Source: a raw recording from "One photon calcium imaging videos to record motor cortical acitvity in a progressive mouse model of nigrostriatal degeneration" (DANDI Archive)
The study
The authors use MitoPark mice, which gradually lose nigrostriatal dopamine neurons, and control mice. They image primary motor cortex (M1) repeatedly at several ages during a reach-to-grasp task, to ask how cortical activity and skilled movement relate to declining striatal dopamine.

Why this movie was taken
It is one recording of many, from control mouse ncb1788 (non-parkinsonian) at the 18-week age point, and was not chosen for what it shows. Excitatory neurons, listed as layer 5 intratelencephalic (IT), express viral CaMKII-GCaMP6f, which brightens as calcium rises when a neuron fires. A head-mounted one-photon microscope views M1 from the side through a prism lens in the freely moving mouse. Left: fluorescence, with out-of-focus glow; any blood vessels look dark. Right: same field, local dF/F with field-wide changes removed, zeroed at each pixel's 25th percentile, black -0.3% to white +3.6%; active neurons flash bright, and vessel edges can show with motion or width changes. The 59.45 s excerpt averages 7 raw 20 Hz frames per frame (about 0.35 s), blurring fast events. No motion or bleaching correction; scale and reach times not given; orientation may be rotated or mirrored.

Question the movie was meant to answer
Which M1 neurons are active during a reach-to-grasp session in a control mouse, when, and in what pattern?

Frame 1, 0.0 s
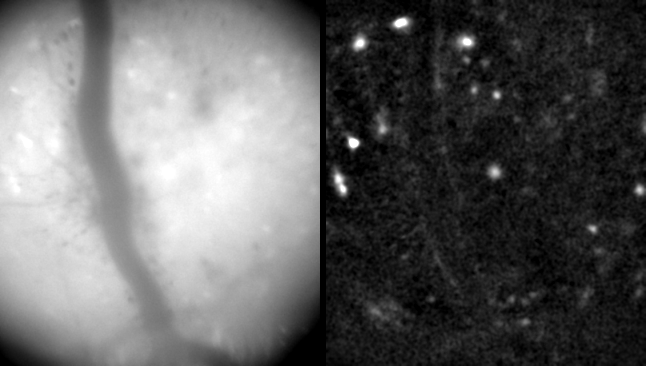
Excitatory neurons in the primary motor cortex of a freely moving control mouse are firing sparsely as the excerpt opens. These cells, listed as layer 5 IT, project within the cortex and to the striatum, where IT axons meet dopamine input from the midbrain. When such a neuron spikes, calcium enters through voltage-gated channels and binds GCaMP6f, which brightens within tens to hundreds of milliseconds and fades more slowly, so each flash reports recent spiking, probably a burst, rather than single spikes. The experiment asks which cells join in, and when, during reaching with dopamine neurons intact.

Right now roughly a dozen compact, soma-sized spots stand above baseline in dF/F, while most of the field stays quiet. The strongest cells lie on both sides of a large blood vessel, several in the narrower strip of tissue beside it, including two touching spots that are probably neighbouring cells active together. Softer, wider spots are probably somata out of focus. The vessel is dark because blood absorbs light and carries no GCaMP; the faint lines along it suggest slight motion or width change, not firing. The raw glow mixes resting GCaMP with out-of-focus neuropil, so it says little about activity. Whether the mouse is reaching is unknown.

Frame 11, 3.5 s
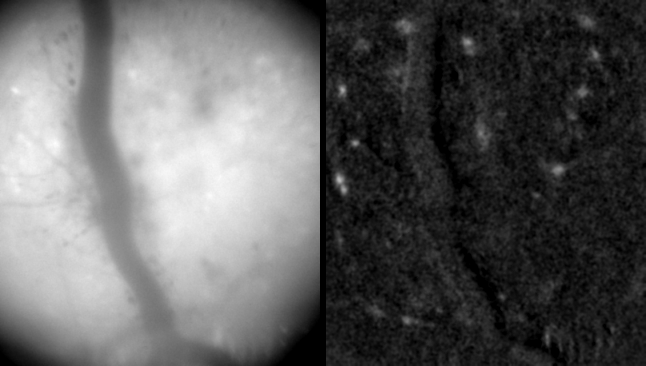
The active set of neurons is turning over: most cells that were bright at the start have stopped or slowed their firing, while a few others take brief turns. The isolated cell across the vessel fades within about 1.7 s, while several cells in the narrow strip dim more gradually. The touching pair dips by 1.0–1.4 s, brightens again at 1.8–2.1 s and only then weakens, so at least one of its cells probably fired a second time rather than simply clearing calcium. Meanwhile, one neuron on the wide side peaks at about 1.0–1.7 s and is weak by 2.8 s, and a faint, dispersed group, including a broad spot beside the vessel, brightens at 2.4–3.2 s. Staggered onsets argue against one synchronous burst, though whether the sequence relates to reaching is unknown.

The raw glow of the whole field also falls by about 2% between 2.5 and 3.5 s, which dF/F removes by design; quieter neuropil, blood volume or a focus change could each cause it. At 3.5 s, one vessel border darkens as the opposite border brightens and nearby somata shift slightly, so the tissue probably moved sideways, which could alter some weak signals.

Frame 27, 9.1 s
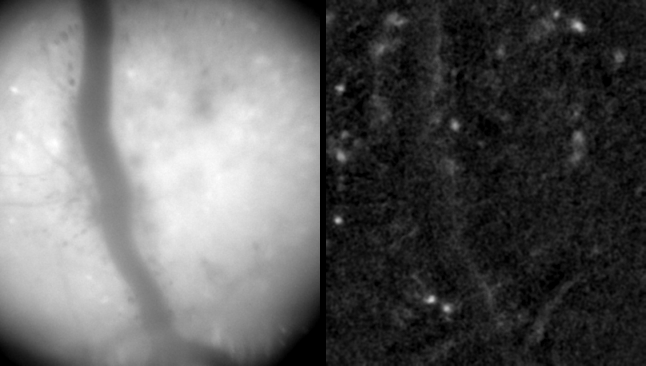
Motor cortex neurons continue to take turns, with more of them active together around 4.5–6.3 s before the field quiets again by 7.3–8.0 s. A cell at the edge of the narrow strip brightens by 4.5 s, is strongest near 6.3 s and fades over the next 2–3 s. Across the vessel, two neighbours are bright by 4.5 s, but one weakens by 6.3 s while the other holds on, so the two cells end their activity separately. Another cell beside the vessel is bright from 6.3 s through 9.1 s, long enough to suggest repeated spiking rather than one calcium decay.

Neurons also return: a strip cell active at 3.5 s goes quiet, then fires more strongly at 6.3–8.0 s. The earlier touching pair fades, and by 9.1 s a different close pair lower in the strip lights up. This recurring, cell-specific firing probably reflects changing input to M1, perhaps linked to behaviour. The vessel's dark border largely disappears by 4.5 s, supporting brief tissue movement earlier.

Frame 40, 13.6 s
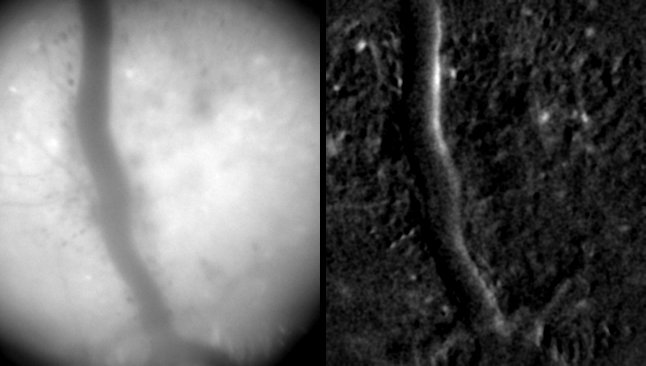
Motor cortex neurons recruit a new, larger group around 10.1–11.2 s, then mostly quiet before the tissue moves sharply, reaching its largest displacement at 13.6 s. A row of cells at the far end of the narrow strip joins in at 10.5 s, while a cell across the vessel rises from 9.4 s, peaks at 10.1–10.5 s and fades slowly. Among close neighbours farther into the wide side, one leads at about 10.1 s and another is brightest at 11.2 s, again favouring overlapping turns over one synchronous burst. In the close pair low in the strip, the stronger cell stays bright until about 12 s, nearly 3 s more, then fades, which probably needs sustained spiking: most transients here fall to half in about 0.7–1.2 s.

The vessel starts leaning toward the strip from about 12 s, is roughly half-way by 13.3 s and furthest at 13.6 s, with little visible width change, giving it paired bright and dark borders and embossing the tissue. The brain probably moved within the view as the mouse moved, though a reach cannot be identified. Weak spots in this frame are unreliable evidence of firing.

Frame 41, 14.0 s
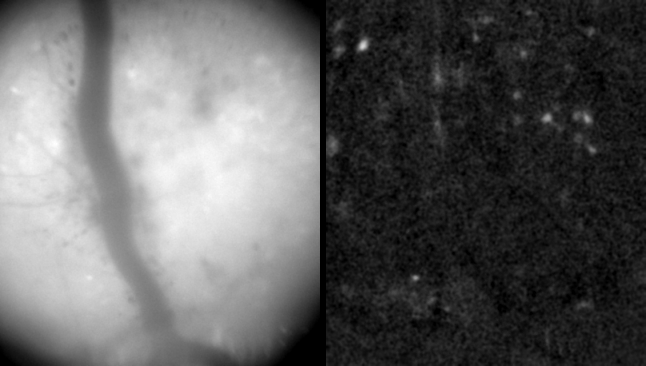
The brain springs back to its resting position within about 0.35 s, and a small group of neurons shows through clearly. The paired borders along the vessel almost vanish, leaving only faint streaks on one side. So quick a return supports brief tissue displacement, since vessel dilation and recovery usually take seconds; a sharp head or body movement is the probable cause.

The cell high in the strip and at least two in the wide side were already bright during the shift and stay bright, each moving back slightly with the tissue, so those signals were probably real firing. By contrast, the spot beside the vessel disappears where a bright resting cell sits in the raw view, so it was probably a motion artefact. More neighbours in the wide-side cluster are now visible, but the shift could have hidden their onset. Most M1 neurons remain quiet, so the movement brought no field-wide burst; any link between this group and the movement is a guess.

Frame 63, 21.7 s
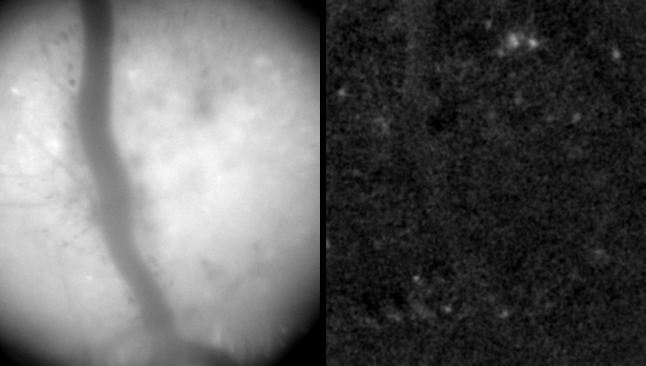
Motor cortex neurons hand activity from one small group to another while the brain shifts twice more. The first shift, toward the strip, peaks at 14.7 s and is nearly gone by 15.8 s; the second is about as large at 17.2 s, then swings slightly toward the wide side at 18.6 s before settling by 19.2 s. The vessel's paired borders come and go with both, so this is repeated displacement, probably from body movement, rather than widening.

The wide-side cluster quiets by 15 s, although one member fires again at 16.1–16.8 s. Three close cells low in the strip are bright at 15.4–15.8 s, two remain at 16.4 s, and all are dim by 17.8 s. As the tissue recovers from each shift, a dispersed set brightens: two spots on the wide side near the vessel at 15.0 s, and again at 18.2 s with a strip cell near the vessel; a patch at the strip's outer edge is active around both. Between them the field is almost silent. A cell higher in the strip rises by 19.2 s, peaks at about 19.6 s and fades by 21.7 s, as low-end cells on both sides of the vessel become weakly active. A tight group at the far edge of the wide side builds from 20.6–21.3 s and is clear at 21.7 s, its members probably sharing input. Onset in still tissue favours real firing; its link to reaching remains unknown.

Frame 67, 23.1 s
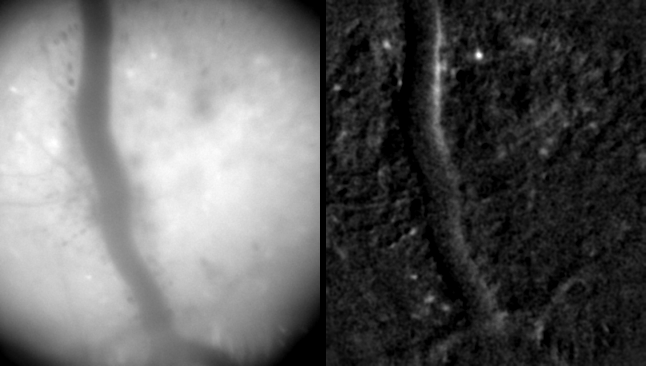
Motor cortex neurons pass activity through several brief turns before the brain shifts again. The tight group at the far edge of the wide side breaks up within 0.7 s: one strong member fades while its neighbour still glows at 22.4 s, so any shared input does not lock their firing together. Single cells elsewhere on that side flash for about one frame each at 22.0 and 22.4 s, probably short bursts. Low in the strip, several neurons strengthen by 22.4 s and stay bright at 22.7 s.

At 22.7 s the vessel moves toward the strip again, as at 13.6 s, and the displacement deepens at 23.1 s, so a movement is still under way. The low-strip activity began beforehand, so it is probably real; one such order cannot show that it drives the movement. One wide-side cell near the vessel rises from faint at 22.7 s to intense at 23.1 s. Its raw signal brightens too and its position stays fixed relative to the tissue, so it has probably just fired a strong burst.

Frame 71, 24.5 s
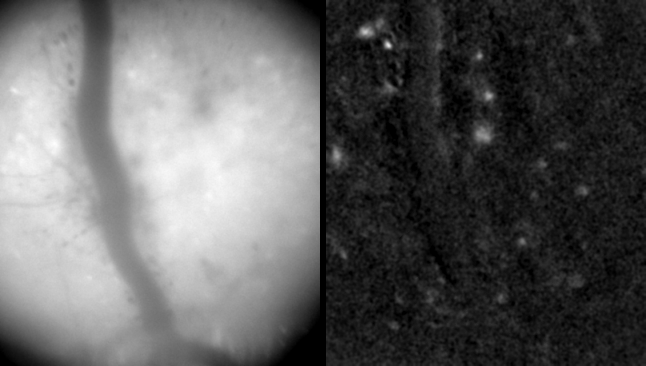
Motor cortex neurons recruit a new, dispersed group after the brain returns to rest. The vessel's paired borders are almost gone by 23.4 s, so the displacement lasted under a second. The wide-side cell that flared at 23.1 s stays bright after this return and fades steadily through 24.5 s, supporting a real burst followed by calcium clearance, perhaps with some further spiking.

High in the strip, one cell strengthens at 23.4 s, is strongest around 23.8–24.1 s and then weakens as its neighbour brightens. The low-strip group dims meanwhile. From 24.1 s, two spots below the fading wide-side cell, one at the strip's outer edge and a weaker strip cell near the vessel brighten together. These are the same places that lit at 18.2 s, again about a second after a shift toward the strip, so they may form a recurring group that shares input. The softest spots are probably out-of-focus somata, and a small focus change could also brighten them. Slight motion at 24.5 s makes the mottling around small dark structures in the strip unreliable as firing.

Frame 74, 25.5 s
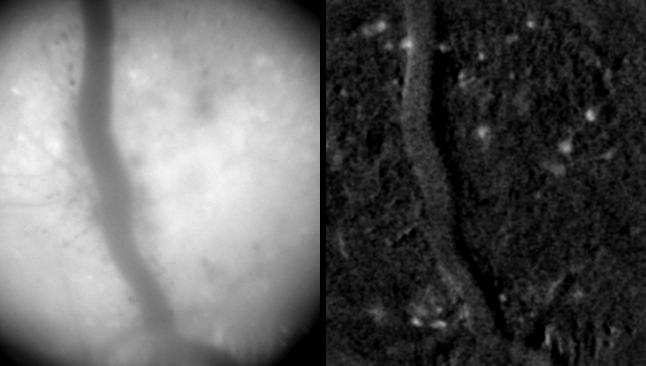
Motor cortex neurons shift activity again as the brain moves in the opposite direction from the 13.6 and 23.1 s shifts. In the column near the vessel, the middle cell fades by 25.2 s, while the lowest stays bright as its broad glow shrinks to a compact core; an overlapping or out-of-focus neighbour has probably fallen quiet. Farther into the wide side, one neuron brightens at 24.8 s and another by 25.2 s, again a staggered recruitment. New spots also appear close to both sides of the vessel at 24.8 s, and the low-strip group returns by then, strongest at 25.2 s.

The vessel's wide-side border darkens from 25.2 s and deepens by 25.5 s as its strip-side edge brightens, so the tissue is probably moving toward the wide side. Low-strip firing again begins before the main displacement, but it also faded before the 13.6 s shift, so any tie to movement remains a guess. The fine mottling at 25.5 s is motion.

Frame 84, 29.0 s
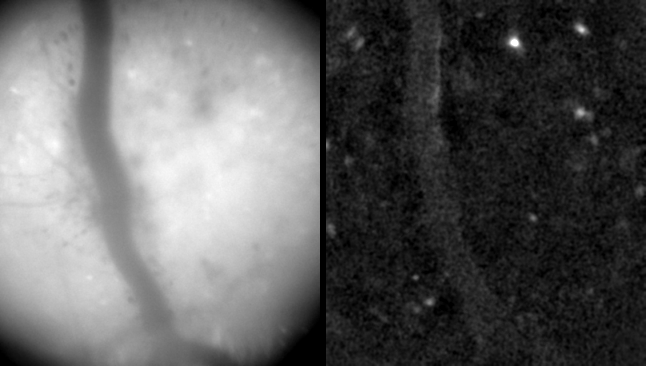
Motor cortex neurons change their active group again while the brain moves toward the wide side twice. The first shift is held from 25.5 to 26.6 s and is gone by 27.3 s; a second, shorter one appears at 28.0–28.3 s. The vessel's dark wide-side border fades within about 0.7 s as the first shift ends and then returns, which favours repeated tissue displacement, perhaps from a held and then repeated body movement, over dilation.

Two touching wide-side neurons trade prominence: one flares at 26.6–26.9 s and fades, its neighbour matches it by 28.0 s, and by 28.3–29.0 s the newcomer is stronger, so nearby cells again fire separately. High in the strip, cells strengthen by 28.0 s and fade by 29.0 s; the low-strip group, vivid at 26.6–27.3 s, also quiets.

One wide-side neuron is active at 26.6–27.3 s, dims at 28.0 s, then flares from 28.3 s to a peak at about 29.0 s. Its raw signal brightens and its peak comes in nearly resting tissue, so this is probably a fresh burst; any link to movement or reaching remains unknown.

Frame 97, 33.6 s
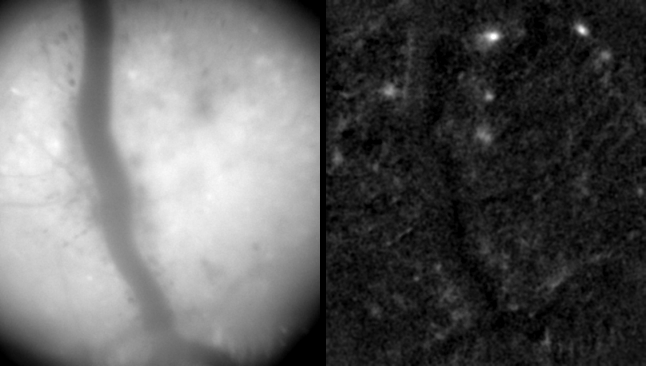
Motor cortex neurons wind down to a lull and then re-engage, and some of the same cells come back together. The neuron that flared at 29.0 s weakens steadily and is faint by 31.5 s, when most of the field is quiet. At 29.7 s, one strip cell near the vessel and two spots across it on the wide side are active together. They fade at different rates, then all three stand out again at 33.6 s in the same places, with the strip's outer edge weakly joining. These places also lit together at 18.2 and 24.5 s, which strengthens the case for a recurring group with shared input.

At 31.9–32.2 s, cells at the low end of both strip and wide side light up, and most are dim by 32.9 s. The vessel shifts sharply toward the strip at 32.6 s, is already easing by 32.9 s and has passed slightly beyond rest by 33.6 s, so the group again returns about a second after such a shift. An intense neuron appears beside the earlier flaring cell from 33.2 s and peaks at 33.6 s. Its compact peak suggests a real burst; any link to movement or reaching remains unknown.

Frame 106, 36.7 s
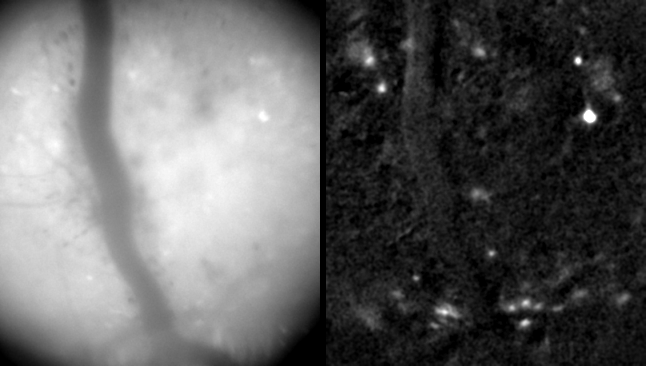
Motor cortex neurons build from scattered activity into a broader, sustained episode that includes many low-end cells. The two brightest wide-side cells at 33.6 s give way to others: a cell near the vessel is strongest at about 34.3 s and fades by 35.7 s, while a diffuse cluster higher up narrows to one strong cell at 35.7 s that then weakens. Farther into the wide side, one neuron climbs from faint at 33.9 s to intense by 35.7 s and stays there. Its raw signal also brightens clearly, so repeated spiking is probably loading it with calcium. A neighbour joins by 35.0 s.

Low-end cells, weak at 34.3 s, strengthen on both sides of the vessel by 36.4 s, as two strip cells higher up also brighten. Only about one of the cells lit there at 32.2 s clearly lights again, so this looks more like local recruitment at the low end than return of a fixed row. Mild displacement toward the wide side from 35.0 s may distort the elongated shapes there, but the sustained bright points are probably firing. Any link to reaching remains unknown.

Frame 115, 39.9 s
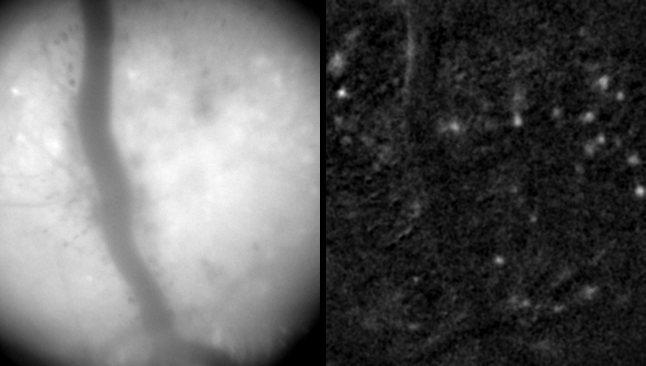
Motor cortex neurons let the broad episode wind down, then a new dispersed group switches on at the far side of the wide region. The low-end cells dim on both sides of the vessel from 37.1–37.4 s and are mostly weak by 38.5 s. The intense wide-side neuron holds until about 37.8 s and then fades over about 2 s, to only modestly bright at 39.9 s, probably from dwindling spiking plus clearance of its large calcium load. High in the strip, two cells fade as a third, nearer the outer edge, brightens at 37.8 s and stays active to the end.

After a sparse moment at 39.2 s, about half a dozen cells around that fading neuron, and two nearer the vessel, are bright by 39.9 s. Such close onsets suggest shared input, though finer timing is lost. The tissue has leaned slightly toward the wide side since 35.0 s and changes little as these cells switch on, so the recruitment does not follow an obvious shift; any behavioural link is a guess.

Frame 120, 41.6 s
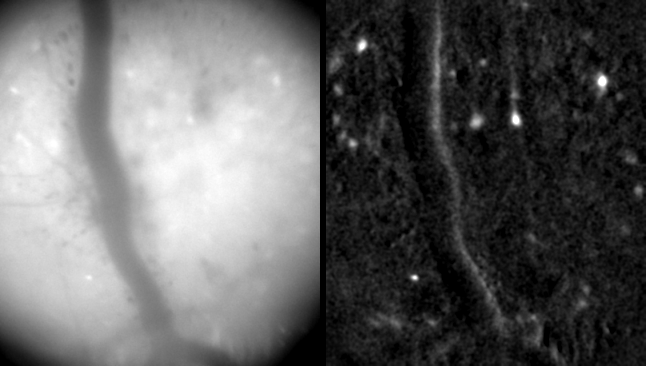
Two motor cortex neurons now light up along thin processes as well as their cell bodies. The far wide-side group fades over about a second, while a cell between it and the vessel strengthens, paired with a spot just above it at 40.6–40.9 s. By 41.3 s the lower soma dominates and a fine line runs upward through that spot's position. A neighbour nearer the vessel brightens from 40.9 s with its own slender process. These are probably apical dendrites of pyramidal cells, lying in the plane of the prism's side view and pointing toward the cortical surface. Back-propagating spikes or dendritic calcium spikes could load them; this time resolution cannot tell which. The upper spot dims as the soma below keeps brightening, and it was also active at 10.1 s before that soma was, so it is probably a second cell overlapping the process.

At 41.6 s the brain shifts toward the strip. A high-strip cell active since 40.6 s and a far wide-side cell both intensify, and the latter also brightens in the raw view, favouring real bursts. A low-strip cell has brightened gradually since about 40.2 s, before the shift, so its rise is probably firing rather than motion.

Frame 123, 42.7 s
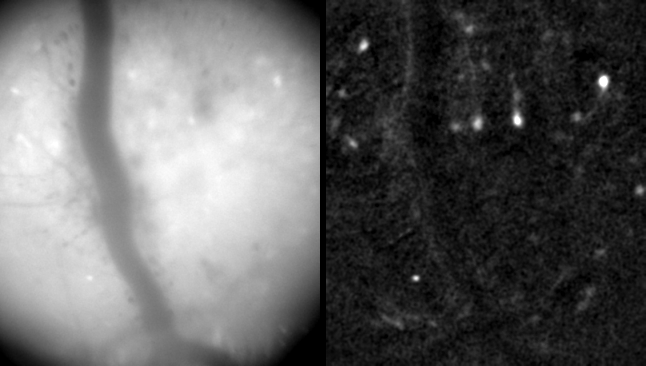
The brain returns almost to rest by 42.0–42.3 s, and the strongest motor cortex neurons keep their calcium signals, so their activity outlasts the shift. The far wide-side cell stays intense throughout, as the high-strip cell eases slightly, probably reflecting continued spiking. The low-strip cell also persists in nearly still tissue.

The cell with the apical process stays bright at its soma, while the tapering line above it is clearest at 42.0 s and fainter and shorter by 42.7 s. Dendritic calcium is probably clearing sooner or being refilled less; in other layer 5 neurons, calcium signals also decay faster in dendrites than in the soma (PMC6974354). The spot on the line is now weak beside the saturated soma, which fits a separate, fading cell. The neighbour nearer the vessel dips at 42.0 s, then recovers as another cell beside it, active before the shift, returns by 42.7 s. Lower in the strip, one cell is brightest at 42.0 s and then fades. These separate time courses argue against one shared burst; any link to reaching remains unknown.

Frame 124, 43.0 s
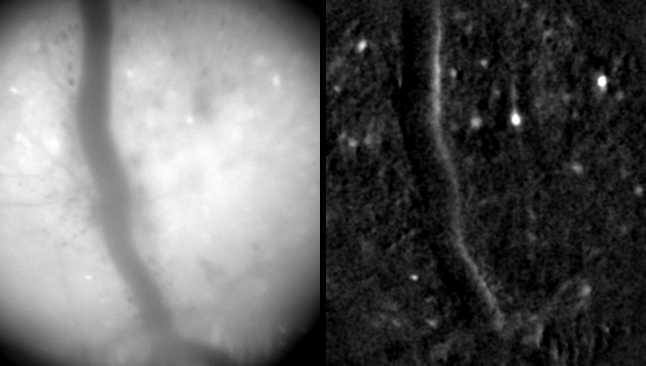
The brain shifts toward the strip again while motor cortex activity narrows to a few persistent neurons. The vessel's strip-side border darkens as its opposite border brightens within about 0.35 s, and active somata move slightly the same way, so this is displacement rather than dilation.

The far wide-side cell and the cell with the apical process stay intense, probably through continued spiking. The latter's raw soma signal rises again as its process becomes slightly clearer, so renewed spikes may be refilling both, although the shift may alter the process's shape. The process now forms a smooth taper from the soma, with the upper spot no longer distinct, as expected if that spot was a separate cell that has fallen quiet. The neighbour dims, and the cell that had just returned beside it is lost, so these neurons again part ways.

A new spot close to the vessel has a dark companion and overlies a bright resting spot, so it is probably motion, as at 13.6 s. One farther into the wide side lacks such pairing and may be real firing.

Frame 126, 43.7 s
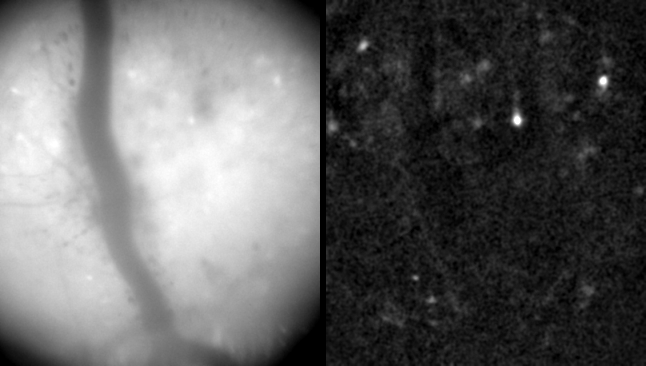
The brain eases back toward rest over about 0.7 s, and a few motor cortex neurons carry their activity through the return. The vessel's paired borders weaken by 43.4 s and are nearly gone by 43.7 s, so this was another brief displacement. The far wide-side cell and the cell with the apical process stay intense, now for about 2 s, which probably needs continued spiking. The process itself fades and shortens as its soma holds, so dendritic calcium may be falling first, although the tissue movement also changes its apparent shape.

The neighbour nearer the vessel dims steadily, and low in the strip one cell weakens as another is brightest at 43.4 s. The suspected motion spot beside the vessel disappears as the tissue settles, while a cell just beyond it persists and is joined by a faint neighbour, favouring real firing. A spot at the strip's outer edge appears at 43.7 s, but the shift may have hidden its onset.

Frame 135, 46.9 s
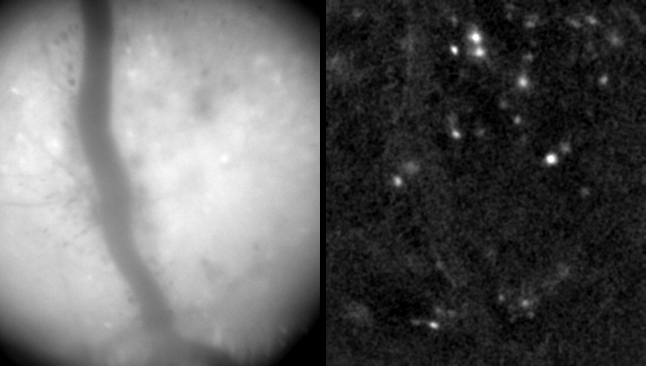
Motor cortex neurons hand activity from two persistent cells to a broad new group, mostly after the brain settles. The tissue shifts sharply toward the strip at 44.1 s and is nearly back by 44.4 s, another brief displacement. As it returns, the recurring dispersed set seen at 33.6 s (a strip cell near the vessel, the strip's outer edge and two wide-side spots) brightens weakly at 44.4–44.8 s. The cell with the apical process fades from then and its process is lost first, supporting earlier dendritic clearance now that the tissue is still. The far wide-side cell also weakens, probably as spiking winds down.

By 45.5 s, a neuron deeper in the wide side fires strongly. It intensifies and holds through 46.9 s, and brightens in the raw view too, favouring repeated spiking. A strip cell beside the vessel strengthens more gradually, while a low-strip pair active from 44.8 s is reduced to one main cell by 46.9 s. High in the wide side, a diffuse patch at 46.2 s gives way to compact bright somata, perhaps as neuropil or out-of-focus signal fades. These staggered onsets suggest spreading recruitment; whether it accompanies a reach is unknown.

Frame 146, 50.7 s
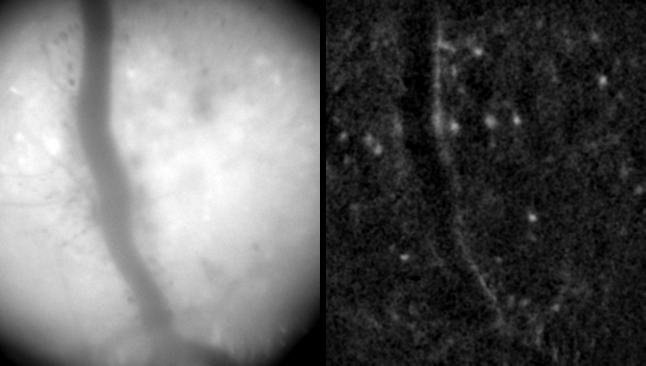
Motor cortex neurons let the broad episode shrink to a few persistent cells, then hand over to a sparse new set as the tissue rocks one way and then the other. The intense deep wide-side neuron is fading by 47.6 s, while close neighbours brighten through 48.3 s and then weaken. High in the wide side, one member of a tight trio drops out by 48.3 s, but another intensifies and stays bright to 49.3 s, probably through repeated spiking. The strip cell beside the vessel and the low-strip cell also decline.

The vessel leans toward the wide side at 47.6 s, eases, then leans harder at 49.0–49.3 s. By 50.0 s it is nearly back, and new compact cells fire in the strip and deep wide side, favouring real bursts; both weaken by 50.7 s. The tissue then moves slightly toward the strip. The line beside the vessel is at least partly motion, although the vessel's lower part also measures slightly narrower than earlier, which would brighten its borders too. The spot touching the line is doubtful, whereas the two farther away are more probably firing. Any link to reaching remains unknown.

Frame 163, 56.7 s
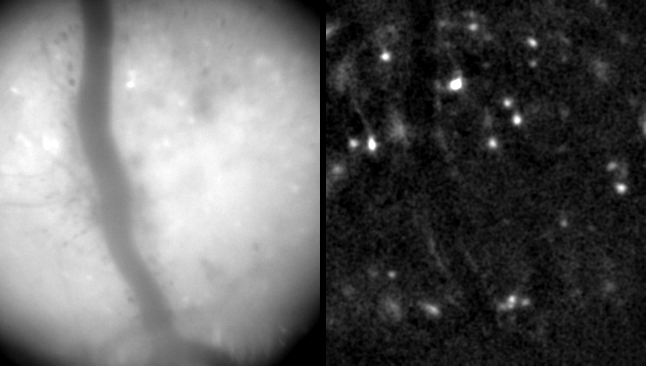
Motor cortex neurons build from the sparse set into a broad, staggered episode that is strongest once the brain settles. High in the wide side, several cells fire by 51.8 s; two stacked neighbours are intense at 52.8–53.9 s and then fade. The neuron that showed an apical process at 41–44 s fires again in two bouts, dipping near 53.5 s and flaring at 54.6 s with a faint upward line but no spot above it, and two neighbours join by 55.6 s.

Low-end cells are active on both sides of the vessel at 51.8–52.2 s and more strongly at 56.7 s. Much the same cells take part both times, but most differ from those lit at 36.4 s, so the low end is repeatedly recruited without one fixed row.

The vessel moves toward the strip at 52.8 s, briefly the other way at 53.9 s and toward the strip again at 54.9 s, but is nearly at rest by 56.7 s. One cell beside it, which also fired at about 52 s, is then extremely bright in dF/F and brighter in the raw view, so this is probably a second real burst. A strip neuron also lights up with a slender process, next to an active neighbour. Any link to reaching remains unknown.

